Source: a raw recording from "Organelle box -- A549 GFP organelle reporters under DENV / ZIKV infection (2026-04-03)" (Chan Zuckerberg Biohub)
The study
Live human lung adenocarcinoma A549 cells, each well carrying one GFP-tagged organelle marker, were imaged in 3D every 6 h on a spinning-disk confocal, as uninfected controls or after adding dengue or Zika virus.

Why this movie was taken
It is one of 9 Zika fields (well D5) with the GOLGA2 marker; 9 dengue fields (C5) and 14 uninfected fields (A5, B5) allow comparison. It was not chosen for what it shows. Left panel: GFP-GOLGA2, marking the Golgi apparatus, as a maximum projection that may not span the cells' whole depth (reduced in size, gamma 0.7, fixed contrast; the brightest parts can saturate). Right panel: label-free phase of the same field, one plane, reconstructed from brightfield. Scale 0.352 µm per pixel. There are only 4 frames, at 0, 6, 12 and 18 h after the first; filming began a few hours after virus was added, dose not given. No channel shows which cells are infected. Cells can move, divide or detach unseen between frames. Bleaching, drift and focus are uncorrected. Fields of one well may overlap and are not independent replicates.

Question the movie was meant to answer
Do the Golgi marker's brightness and arrangement, or the cells' shape and number, change over 18 h in the Zika well, and how does this compare with uninfected and dengue wells?

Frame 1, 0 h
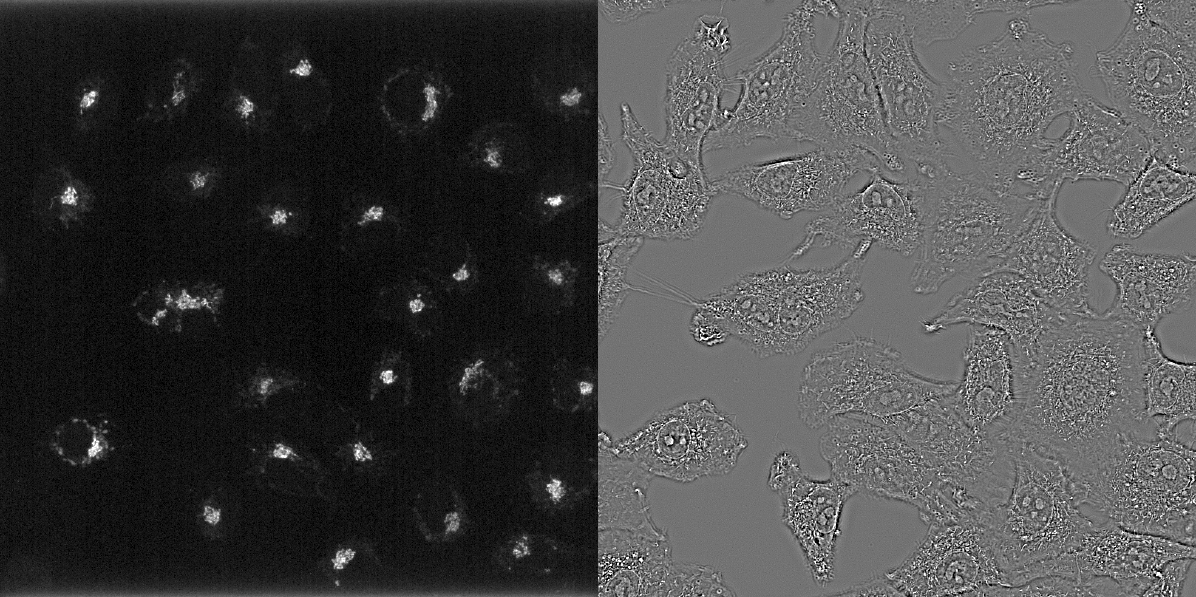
GOLGA2 (GM130) is a matrix protein on the cis face of the Golgi, where it helps tether vesicles arriving from the ER. In interphase mammalian cells, dynein gathers Golgi stacks along microtubules toward the centrosome, and lateral links join them into a ribbon beside the nucleus. Zika depends on this pathway: from other work, it replicates on remodelled ER membranes, and its new particles pass through the Golgi, where their glycans are processed and furin cleaves prM. The experiment asks whether infection disturbs this organization, or cell shape and survival, over the next 18 h.

For now, most cells keep a centralized Golgi, with GOLGA2 in one compact, knotted cluster, as expected of intact ribbons. A few vary: some Golgi extend as beaded arcs around the nucleus, and one elongated mass seems to serve a broad cell that is probably binucleate, or two cells pressed together. Such variety also occurs in healthy A549 cultures, so it does not identify infected cells. The phase view supports a largely healthy, subconfluent layer: cells are spread and attached, with clear nuclei and nucleoli, and only a couple of small, rough bodies that may be debris or dying cells. Hours after virus addition, no widespread Golgi dispersal or cell loss is evident.

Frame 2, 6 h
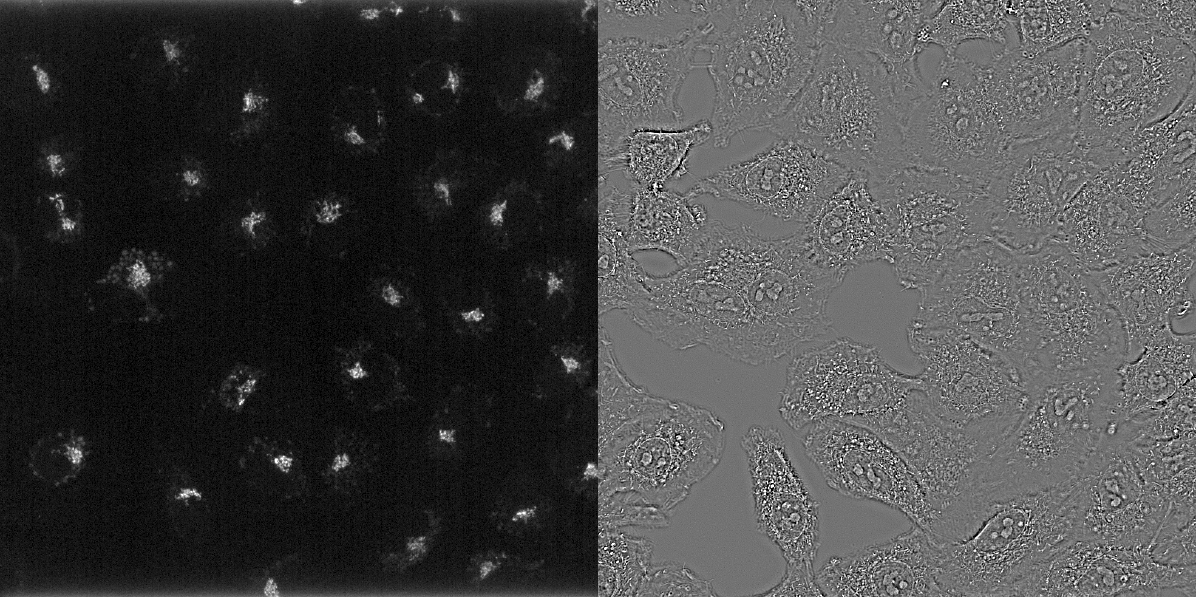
Six hours on, the cells are still maintaining a centralized Golgi. In most, GOLGA2 remains in one knotted cluster beside the nucleus, so there is no general ribbon breakdown. The broad cell has probably gathered its elongated Golgi into a denser mass; phase shows two nuclei in what looks like one continuous cytoplasm, with the Golgi close to both, favouring the binucleate reading. Shared dynein-driven transport toward clustered centrosomes could explain this.

Around that mass are many weakly labelled round bodies, distinct from the bright ribbon. Similar faint bodies already lay beside this Golgi at 0 h, and uninfected cells in other wells carry weakly labelled granules around theirs, though usually smaller, so the bodies are not a sign of infection by themselves. They may be endosomes or lysosomes holding degraded marker, or swollen Golgi-derived vesicles.

The typical Golgi is about a quarter dimmer than at 0 h. One uninfected field dims as much over the same 6 h and another not at all, so this drop cannot yet be assigned to virus.

Meanwhile the cells have spread and moved into many of the gaps, and bare ground has fallen from roughly 17% to 7% of the field. Two small adjacent cells where one stood may be daughters of an unseen division. No cell loss is evident.

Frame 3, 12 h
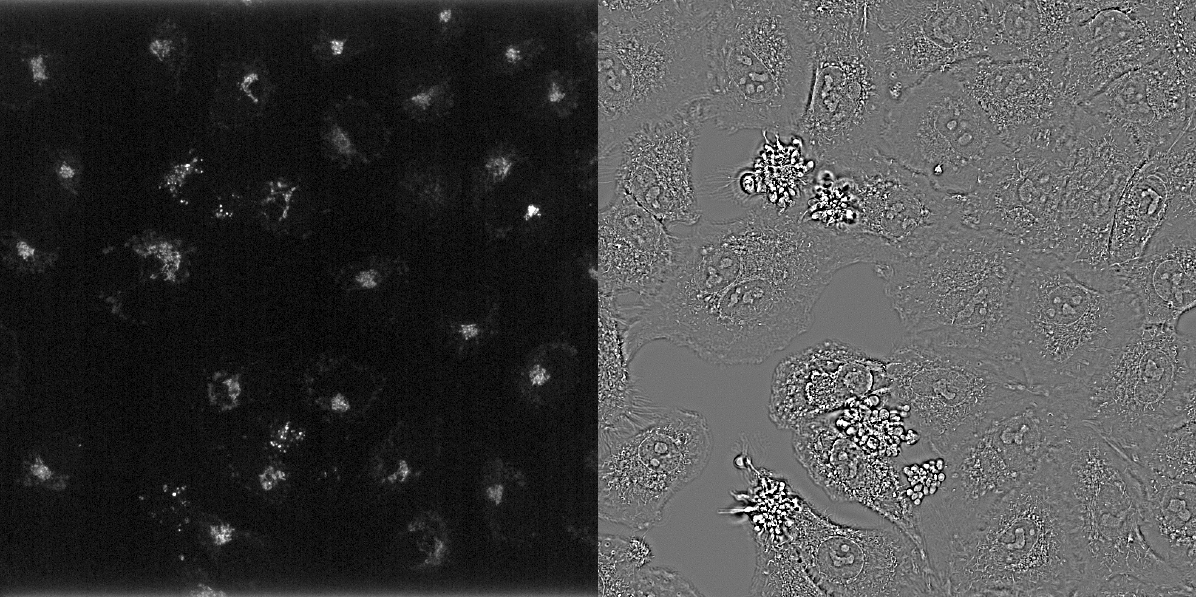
Several cells have probably died by apoptosis since 6 h, the first clear loss of cells here. Phase shows four or five clusters of shrunken, blebbed fragments, one with spiky extensions that may be retraction fibres; some clusters may come from the same cell. In most of them GOLGA2 is scattered bright puncta instead of a ribbon. One corpse lies where a spread cell with a compact Golgi stood at 6 h, so if it is the same cell its Golgi broke up within this interval. From other work, caspases cleave several golgins during apoptosis (PMC4635215), so this breakup probably accompanies death, though the 6 h gap hides the exact order.

Most surviving neighbours still hold a compact juxtanuclear Golgi, so dispersal is not general, but a few living cells have changed. Two beside a corpse have a much coarser, granular cytoplasm than at 0 h, and in one the Golgi, compact at 0 h and beaded at 6 h, is now an open ring. Elsewhere a cell that probably had a bright cluster at 6 h shows only a diffuse haze. The binucleate cell's Golgi has opened into an arc and its round bodies are less distinct, which argues against progressive swelling.

Three uninfected fields from two wells show almost no new corpses by now, whereas another field of this Zika well and a dengue field also contain several. Background death or imaging alone therefore explains this poorly and virus is the likelier trigger, directly or through bystander signalling, although each virus has only one well and infected cells are unmarked.

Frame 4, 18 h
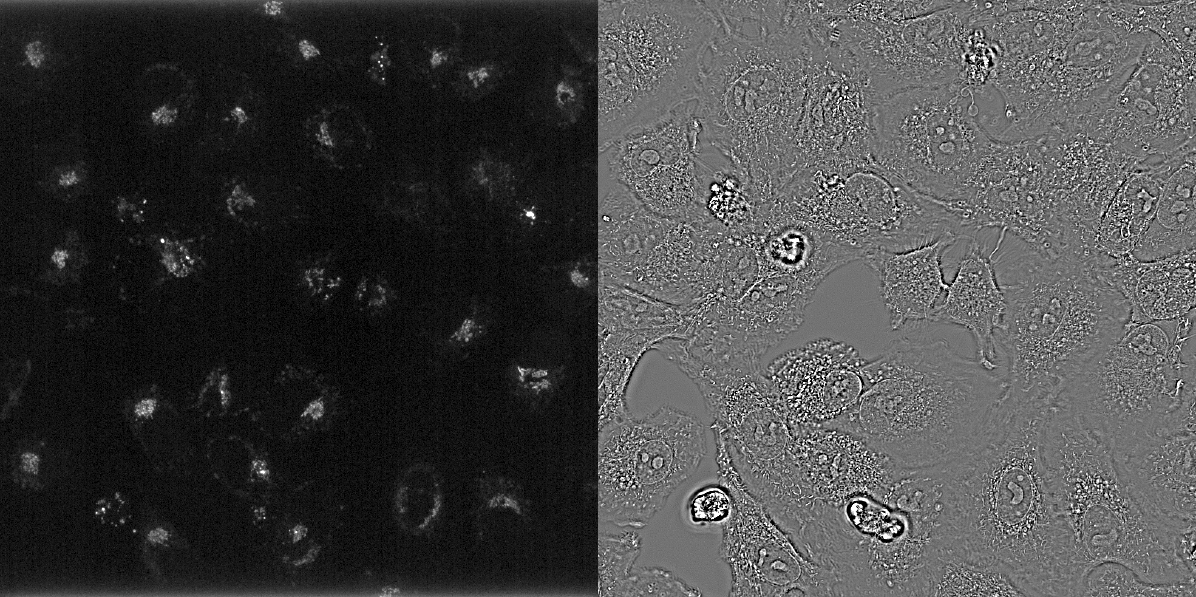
Most living cells still hold GOLGA2 in a juxtanuclear cluster and the open gap has partly filled, so the deaths did not spread into general loss. Yet the Golgi signal has kept fading: a typical living cell's cluster is about 55% as bright as at 0 h, against roughly 75-95% in uninfected fields on the same schedule, so bleaching alone is an unlikely explanation. Living cells may hold less marker or spread it more thinly.

The corpses look more compact and rounded, and several still carry scattered GOLGA2 puncta. One overlies the binucleate cell's Golgi, so its added bright spots may not be that cell's own. A new fragmented body among previously intact neighbours suggests at least one further death.

At the gap's edge, two small, similar cells with retraction fibres, each with a loose GOLGA2 cluster, have replaced one cell with a compact Golgi. They are probably daughters still rebuilding their ribbons; from other work, CDK1 phosphorylates GM130 in mitosis, which promotes Golgi disassembly (PMC6754406). Virus-induced fragmentation is a less likely reading.

One cell whose Golgi was probably a partial loop at 12 h now has it drawn out around most of the nucleus, with bright ribbon-like segments that favour an extended Golgi over marker in the nuclear envelope. The hazy cell persists, and a neighbour that probably had a compact cluster at 12 h now looks diffuse. In other work, dengue and Zika left GM130 diffuse in infected BHK-21 and Vero cells at 48 h (PMC8648732), but an uninfected cell here also showed a ring, so a single ring does not identify infection.

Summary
Golgi stacks are normally carried by dynein along microtubules to the centrosome and linked into a ribbon, with GOLGA2 helping vesicles from the ER to tether at its cis face. Zika particles use this route to mature.

At 0 h most cells held one compact juxtanuclear Golgi. By 6 h they had spread into gaps and stayed centralized, while a probable binucleate cell gathered its elongated Golgi close to both nuclei, amid faint round bodies. By 12 h several cells had died, probably by apoptosis, leaving blebbed clusters; most carried scattered GOLGA2 puncta, as expected if caspases had cut golgins. A few living cells also changed, with ring-shaped or diffuse Golgi and, in two, a coarsely granular cytoplasm. At 18 h the corpses were more compact, at least one further cell had probably died, and two probable daughter cells held loose Golgi clusters. Most living cells still had a juxtanuclear Golgi, but at little more than half its starting brightness, and the layer remained largely continuous. The Golgi system thus broke up in individual cells and faded across the field, without collapsing across the population.

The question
Within the field, yes. Golgi arrangement changes clearly in dying cells and in a few living ones, while most survivors keep a centralized Golgi. Cluster brightness in living cells falls to about 0.73, 0.64 and 0.56 of its starting value at 6, 12 and 18 h. Living cells become flatter and more closely packed; net cell number is uncertain because deaths, probable division and migration across the field edge overlap.

The comparison rests on three uninfected fields (two wells), one more Zika field and one dengue field. By 18 h brightness is about 0.77-0.95 of the start in the uninfected fields, 0.61 in the other Zika field and 0.81 in the dengue field. Uninfected layers close their gaps too and are imaged on the same schedule, so flattening or bleaching alone does not explain the Zika fading, though focus and well differences remain and one uninfected field dimmed temporarily at 6 h. Survivors' Golgi spread is no wider than in uninfected cells, so no general loosening is shown. Corpses number about five here and several in the other virus fields, against none or one or two in uninfected ones. Dengue cells also develop large vacuoles by 18 h, not evident in the two Zika fields. Death and fading therefore go with the Zika well, but one well per virus and unmarked infection cannot prove cause. From other work, wild-type A549 cells resisted Zika-induced death for six days at low dose, while cells lacking RIG-I shrank and blebbed (PMC7349056); the dose here is unknown.

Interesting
1. One Golgi for two nuclei. The probable binucleate cell's Golgi went from elongated (0 h) to dense (6 h) to an arc (12 h). Clustered centrosomes may organize a shared Golgi. Moderately sure of the rearrangement, less of the cause; at 18 h an overlying corpse confuses it. Test: image centrosomes, microtubules and membrane every few minutes, with dynein inhibition.

2. GOLGA2 puncta persist in corpses. Fragments remain fluorescent at 12 and 18 h, so Golgi remnants or cleaved, GFP-bearing marker may outlast death, and some puncta could be mistaken for Golgi dispersal in the living cells beneath. Fairly sure of the puncta, unsure of their content. Test: caspase reporter, death dye, caspase inhibitor and a second Golgi marker.

3. Fading and unwinding in living cells. One Golgi probably went from a cluster (6 h) to a loop (12 h) to a near-complete ring (18 h), and two others became a haze, while the whole field dimmed. Other work found GM130 diffuse in infected BHK-21 and Vero cells but GOLGA2 mRNA raised in BHK-21 (PMC8648732), so fading here would need lower marker expression, faster loss or dispersal. Fairly sure of the fading, less of cell identities; an uninfected cell also had a ring. Test: stain viral envelope or NS3, measure endogenous GOLGA2, and score more wells blind.

